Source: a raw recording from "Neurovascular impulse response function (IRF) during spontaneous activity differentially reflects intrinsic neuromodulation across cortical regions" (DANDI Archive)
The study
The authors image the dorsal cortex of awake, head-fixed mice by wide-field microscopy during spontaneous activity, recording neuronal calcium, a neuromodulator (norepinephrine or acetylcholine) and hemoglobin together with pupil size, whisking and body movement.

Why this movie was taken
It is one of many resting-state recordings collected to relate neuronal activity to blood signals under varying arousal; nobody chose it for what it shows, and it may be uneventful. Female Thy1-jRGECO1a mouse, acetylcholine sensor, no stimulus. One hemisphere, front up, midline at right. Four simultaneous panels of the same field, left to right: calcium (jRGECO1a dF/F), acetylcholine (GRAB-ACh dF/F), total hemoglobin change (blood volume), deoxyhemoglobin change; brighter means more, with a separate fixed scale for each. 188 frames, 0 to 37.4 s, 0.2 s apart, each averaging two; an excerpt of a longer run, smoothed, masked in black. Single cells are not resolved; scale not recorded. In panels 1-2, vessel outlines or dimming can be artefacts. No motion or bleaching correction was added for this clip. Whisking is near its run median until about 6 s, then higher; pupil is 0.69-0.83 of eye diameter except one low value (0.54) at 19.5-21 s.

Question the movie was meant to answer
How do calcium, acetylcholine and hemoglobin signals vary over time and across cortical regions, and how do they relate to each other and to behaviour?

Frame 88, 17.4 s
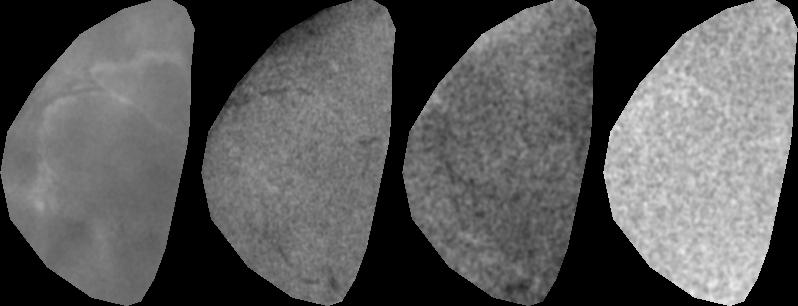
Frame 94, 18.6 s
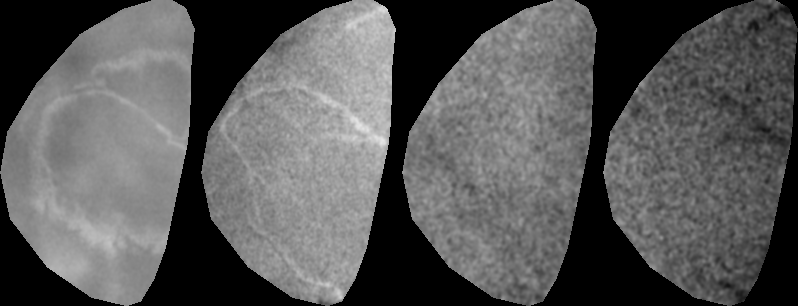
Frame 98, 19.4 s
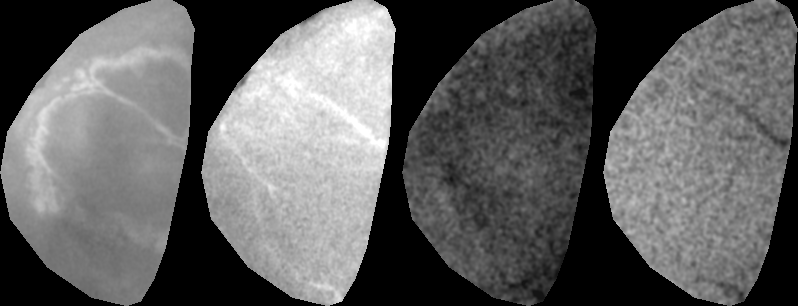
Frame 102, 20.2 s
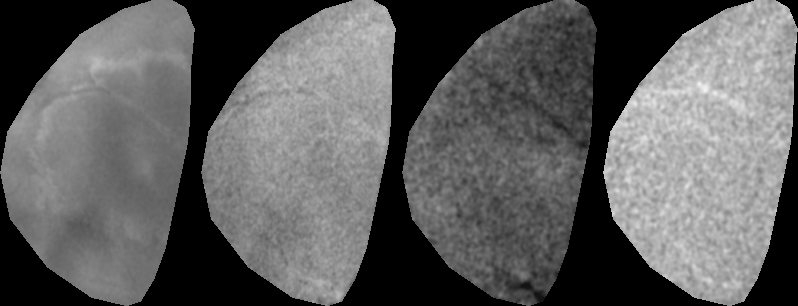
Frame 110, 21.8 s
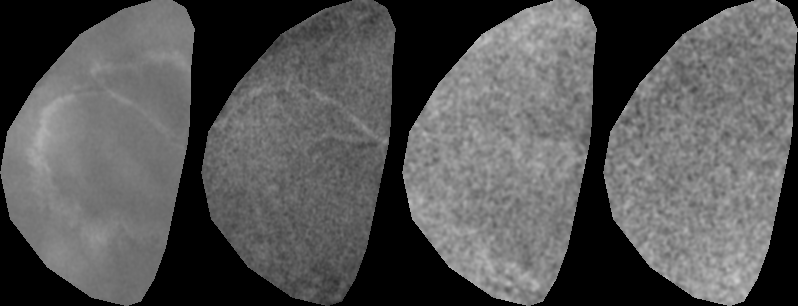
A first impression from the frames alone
A surface artery seems to narrow before its tissue loses blood, then reverses. The branching posterolateral vessel is already darker than its surroundings in blood volume at 17.4 to 18.0 s, while the hemisphere still holds or gains blood. It is darkest at 19.2 s, after the tissue starts to empty at about 18.8 s. Part of the same course is dark again at 23.0 to 24.4 s, then turns bright at 25.4 to 26.6 s. GRAB-ACh shows the opposite contrast along it (bright at 18.0 to 19.4 s, dark near 25.6 to 26.2 s), as expected if it tracks how much hemoglobin lies over the sensor. Deoxyhemoglobin shows no matching line, which fits an artery. Inference: pial arterial tone leads the wide emptying by roughly a second, so the swings would be driven upstream and not be passive subsidence. The notes report constriction at 18.6 and 19.4 s but not this lead or its partial repeat.

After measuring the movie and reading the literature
Surface vessel does not clearly lead blood loss
A branching surface vessel in a mouse's cortex really does darken and brighten more than the tissue beside it, but it dimmed just before only 1 of 8 drops in blood volume in this clip, so the movie does not show the vessel leading the drops by a second.

A branching vessel crosses the posterolateral cortex of this awake mouse. The first reader saw it go dark in blood volume before the hemisphere emptied at about 19 s, and inferred that arterial tone leads by about a second.

That timing fails first: in the second before a drop, the vessel's contrast with tissue fell in 1 of 8 drops in this clip, and not in the claimed one, where it changed by 0.000. Across all six movies it fell in 7 of 43. Four of those seven come from one animal (4 of 8 drops), where the overall lag is nevertheless 0.04 s.

The dark vessel is real. Against its flanks it is 0.09-0.12 uM low at 17.4-18.0, 19.0-19.6 and 23.0-24.4 s, then 0.32 uM high at 25.4-26.6 s; identical masks elsewhere scatter by 0.02-0.03 uM. Trunk and branches differ between dark spells. Acetylcholine-sensor contrast is opposite here (r -0.89), as vessel occlusion predicts (PMC12119086), but in only 3 of 5 other movies. A shift fit does not explain the line; raw frames could not be registered. The vessel is probably, not certainly, an artery.

The dark spell began by 15.0 s and stayed flat while the hemisphere fell and refilled. Over the clip the vessel leads the hemisphere by 0.04 s and its contrast by about 0.3 s (p 0.07). Simulated one-second leads never come out that small. No other movie shows a whole-clip lead near one second (lags -0.37 to +0.27 s).

Some results favour a short lead: the first 25 s alone suggest 0.75-0.97 s without significance, the mean half-crossing lead is 0.21 +/- 0.09 s, simulated zero lead gives zero, and both movies of this mouse are positive. Subtracting tissue magnifies small differences, the fitted equivalent being 0.05 s, so I leave a lead of 0.1-0.4 s open.

The bright reversal may be local hyperemia: posterior calcium leads vessel contrast by 1.2 s (r 0.56, p 0.002), but this rests on two events after 22 s and is absent earlier (p 0.17). It does not explain the dark spell, whose cause is unknown. Diameter, direction of cause and passive subsidence are untested.

Zero is a run baseline and the clip is a smoothed 37 s excerpt, so 'dark' is not a diameter and a single apparent lead can be chance. The record is silent and the source paper was not found. The nearest opened paper, PMC12361817, already reports arterial-wall vasomotion reaching veins 0.33 +/- 0.58 s later in awake mice. Nothing new is established.

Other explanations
1. Pial tone leads the emptying by about 1 s. For: contrast already negative before 18.8 s; 0.75-0.97 s lead in the first 25 s, not significant. Against: 1 of 8 drops, flat beforehand, 0 of 5 other movies with such a whole-clip lag. About 5%.
2. A real short contrast lead (0.1-0.4 s) in this mouse. For: both of its 2 movies are positive (0.32, 0.12 s), all five jackknife lags 0.26-0.43 s, half-crossings 0.21 +/- 0.09 s. Against: vessel lag only 0-0.04 s, lags in the other four animals straddle zero, sampling is 0.2 s. About 45%; compatible with the main reading, and it may be only the amplified 0.05 s difference.
3. Lateral brain motion. For: doublets at 33-35 s. Against: symmetric amplitude accounts for the contrast. No raw frames to register. About 5% as main cause.
4. The vessel is not an artery. For: same vessel in the mouse's other movie has HbT-HbR contrast correlation +0.73 to +0.77. Against: no HbR line here. About 20%.
5. Passive subsidence: not tested, cannot be separated from active tone here.

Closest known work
Nearest: PMC12361817 (passages opened). Awake mouse laser speckle; 0.05-0.25 Hz vasomotion strongest in arterial walls, reported to propagate downstream and reach veins 0.33 +/- 0.58 s later. Same: awake spontaneous swings, larger arterial amplitude, sub-second order. Differs: flow index and wavelet amplitude, no blood volume. Left as new here: nothing established.
PMC7481125 (passages opened): awake mice, whisker stimulus; HbT response moves back from arteriole to pial artery at about 1.6 mm/s, diameter peaks at 1.3-2 s. Similar delay to the calcium link; evoked, dilation only.
PMC12119086 (passages opened): hemodynamic occlusion by vessels in GFP and GRAB imaging, including GRAB-ACh3.0; fits the opposite GRAB contrast.
PMC7556878 (not opened; abstract opening): locomotion-driven arterial dilation in awake mice.

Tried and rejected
Phase-scrambled cross-correlations for whole clip, first 25 s, 15-28 s and 15-22 s (short windows uninformative, p up to 0.95; one lag of -2.5 s). Half-crossing times: unstable, with outliers of 0.6 and 1.15 s. Shifted-mask null and displacement fit. Jackknife and separate trunk/branch lags (0.39 s, r 0.23; 0.29 s, r 0.57). A first hand-picked look at four onsets was replaced by a count of every drop. Boxes avoided ruler-straight artefacts in two movies.
Processing: panels are change from baseline, smoothed 1.5 px, two frames averaged, excerpted. No consecutive duplicates; about 0.2% of pixels saturate at either end. Zero is a run baseline, so 'dark' means below baseline, not a measured diameter; a 37 s excerpt can show a chance lead; 0.2 s sampling limits short leads. The vessel contrast itself exceeds what these produce.
Not possible: raw-frame registration, two-photon diameter, whole run.

